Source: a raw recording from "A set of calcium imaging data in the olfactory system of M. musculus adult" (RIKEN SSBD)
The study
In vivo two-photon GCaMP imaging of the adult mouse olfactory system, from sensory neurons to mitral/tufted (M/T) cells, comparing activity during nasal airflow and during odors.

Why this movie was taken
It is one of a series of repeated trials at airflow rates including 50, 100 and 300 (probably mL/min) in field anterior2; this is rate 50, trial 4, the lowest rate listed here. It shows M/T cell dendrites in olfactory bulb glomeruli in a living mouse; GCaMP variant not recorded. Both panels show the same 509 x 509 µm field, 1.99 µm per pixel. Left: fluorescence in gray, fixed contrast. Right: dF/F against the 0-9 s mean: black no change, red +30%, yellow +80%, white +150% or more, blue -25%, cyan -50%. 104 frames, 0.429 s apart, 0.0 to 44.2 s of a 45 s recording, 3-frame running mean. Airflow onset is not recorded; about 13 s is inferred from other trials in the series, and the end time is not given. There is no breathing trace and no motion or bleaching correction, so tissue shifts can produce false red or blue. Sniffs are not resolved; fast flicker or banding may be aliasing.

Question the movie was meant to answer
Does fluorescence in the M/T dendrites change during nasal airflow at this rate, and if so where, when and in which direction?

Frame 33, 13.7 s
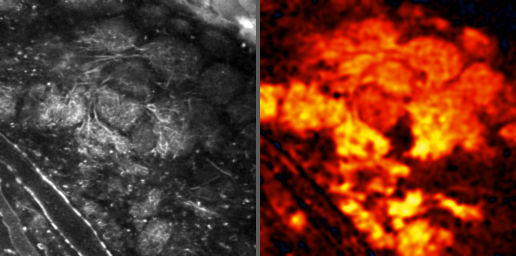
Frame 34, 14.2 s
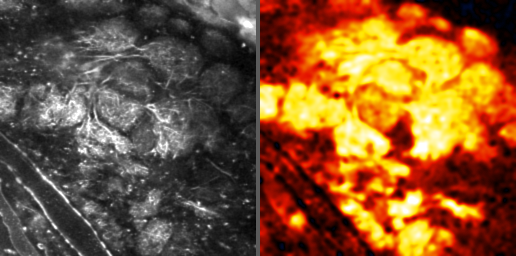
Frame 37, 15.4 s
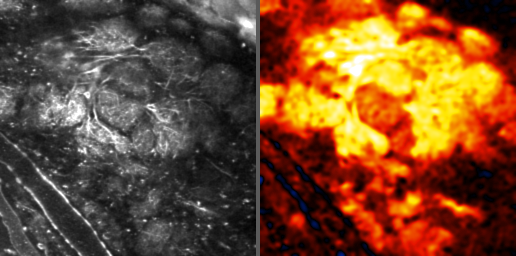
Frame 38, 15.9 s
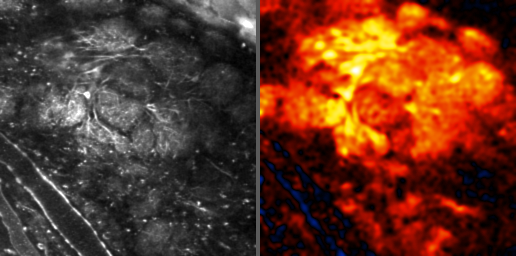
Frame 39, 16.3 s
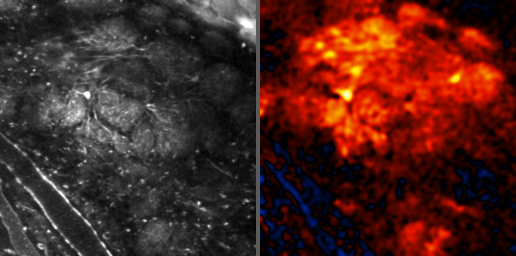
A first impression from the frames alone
One glomerulus responds late, rising while its neighbours fall. Seen: its tufts are almost silent at 13.7-14.2 s while neighbours on the same scan lines gain 60-120%. They reach about 36% at 15.4 s as the neighbours fade. Line timing cannot explain this, and stray light would fall with the neighbours. The earlier notes report the same late peak in five other trials of this field. Inference: sensory axons with a weakly pressure-sensitive receptor, slow polysynaptic drive through external tufted cells, or release from early interglomerular inhibition. Onset-silent, decay-phase excitation suggests a timing code for air pressure, not just a strength code.

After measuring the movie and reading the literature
One smell-map unit responds late to air
When air starts flowing into a mouse's nose, one small input unit of the smell centre (a glomerulus) brightens about 0.7 seconds after its neighbours in all six recordings checked of this one field, although the recordings cannot show why.

What cannot be tested here comes first: the sensory input to this glomerulus, the effect of blocking inhibition, the breathing rhythm and focus depth. The cause of the delay is therefore inference; the delay itself is measured.

A glomerulus gathers the axons of one kind of olfactory sensory neuron onto the dendrites of a small set of mitral and tufted cells. In this field the start of airflow lights nearly every responding glomerulus within one or two frames. A small round one, about 32 µm across, stays near baseline while tufts on both sides, on the same scan lines, double in brightness; it then rises to about 50% and peaks as they fade.

It was late in 6 of 6 movies, by 0.54-0.81 s at half-rise, mean 0.68 s. That is one glomerulus in one field, probably one animal. Its peak is two frames late in five movies and one in the sixth. No other disc of its size, of 902 measured in every movie, was consistently 0.3 s late. The public data are 3-frame averages, but the averaging is the same everywhere; giving it the neighbours' waveform plus its own noise never produced more than 0.21 s. Same-row comparison removes raster timing, and dropping clipped pixels changes nothing. Scattered light, about 15% of the neighbours' signal, shortens the apparent delay; removing it gives 1.0-1.2 s.

I favour slow or late sensory input (about 50%), because dual imaging finds that mitral/tufted timing largely follows glutamate input. Inhibition by the fast glomeruli, then release, is the main rival (25-30%). Its key test is undecided: with 15% scatter removed the signal dips at onset in 6 of 6 movies, with 10% removed in 4 of 6, with none removed in 1 of 6, or in none against a baseline taken just before onset. In the 300 trial the neighbours stay bright while it still rises, and its later undershoot, seen in the other five, is absent at 18-25 s.

The reader's code for air pressure is not supported: the delay shows no consistent change from 50 to 300, with one trial at 300. The neighbours' first peaks are alike at all rates, so the onset stimulus may barely differ. Trace odour is not excluded.

The nearest paper opened is PMC8059884: glomerulus-specific latency in mitral/tufted signals, for odours, over about 0.1-0.2 s. What is left as new is one reproducible case of about 0.7 s at airflow onset. The probable source, Iwata et al. 2017, could not be opened and may plot it. I score it as a new case of a known kind.

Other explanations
1. Early inhibition by the fast glomeruli, then release (about 25-30%). The decisive measurement came out undecided. Mean of frames 32-34 against the 0-9 s-type baseline: with 15% scatter removed negative in 6 of 6 (-3 to -16%, mean -8.3, SEM 2.0), with 10% removed negative in 4 of 6 (mean -2.7, SEM 2.1), with none removed positive in 5 of 6 (mean +8.4). Against a baseline just before onset (frames 27-31): 15% removed, negative in 6 of 6 (-4.6 to -12.1%); 10% removed, -7.3 to +1.6%; none removed, positive in 6 of 6. In 50_2, the largest dip, the target was already 5-9% low before onset. Quiet-period SD is 3-5%. The target falls 6-8% below baseline at 18-25 s in the five 50/100 trials but is +4% in 300_3. Also against: in 300_3 the neighbours stay bright (about 95%) while the target still rises. For: a preprint reports suppression of late channels by early ones (PMC12236928).
2. Slow polysynaptic drive via external tufted cells, or mitral rather than tufted dendrites (about 15%); untested. Inhalation-linked mitral latencies and durations are broader than tufted ones (PMC6597857).
3. Artefact (about 5%). The same 3-frame mean applies to every pixel and cannot delay one glomerulus alone; raster timing is excluded by same-row comparison; scatter and clipping do not create the delay. Axial movement was not measurable.
4. A code for air pressure (the reader's conclusion): not supported; no consistent change of delay with rate.

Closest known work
Nearest opened: PMC8059884. Same: glomerulus-specific onset latency and duration in M/T glutamate and calcium signals, with suppressive and biphasic cases. Differs: odours, latency spread about 0.1-0.2 s. Left as new: one reproducible case of about 0.7 s delay at the onset of airflow.
PMC12236928 (opened; preprint): early glomeruli drive their M/T cells, later ones are suppressed; odours, tens of ms, M/T cell bodies.
PMC6397951 (opened): glomerulus-specific latency in juxtaglomerular cells over about 150 ms; odours.
PMC6597857 (opened): M/T onsets later and more varied than sensory inputs; some tufted cells excited or suppressed by clean air.
PMC13116878 (opened): airflow affects glomeruli to different degrees, citing OSN axon responses in about half of glomeruli; amplitude, not latency.
PMC3610170 (opened): M/T fluorescence rises with sniff bursts in clean air; no late glomerulus in the passages read.
PMC11908152 (opened): excited and suppressed M/T glomeruli to odours; no delay in the passages read.
PMC3027679 (not opened; abstract): nasal flow rate and odour responses in rat bulb.
Iwata 2017: not available.

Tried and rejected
Scatter as the source: rejected, it has the neighbours' timing and subtraction lengthens the delay. Raster timing: rejected by same-row comparison. Clipped neighbours: rejected, 0.54-0.80 s without them. Noise or 3-frame averaging: rejected, at most 0.21 s in 2,400 simulated draws. Weak amplitude: rejected, equally weak same-row discs are at most 0.28 s late apart from one tail-driven 3.38 s value in 300_3. Lateral drift: 0.25 px or less. Rate dependence: none seen, small n. A proven onset dip: not accepted, its sign depends on the scatter fraction. Coupling with neighbours at rest: r from -0.33 to 0.68, uninformative. Frames 89-90 of 100_3 are duplicates, outside the window used.

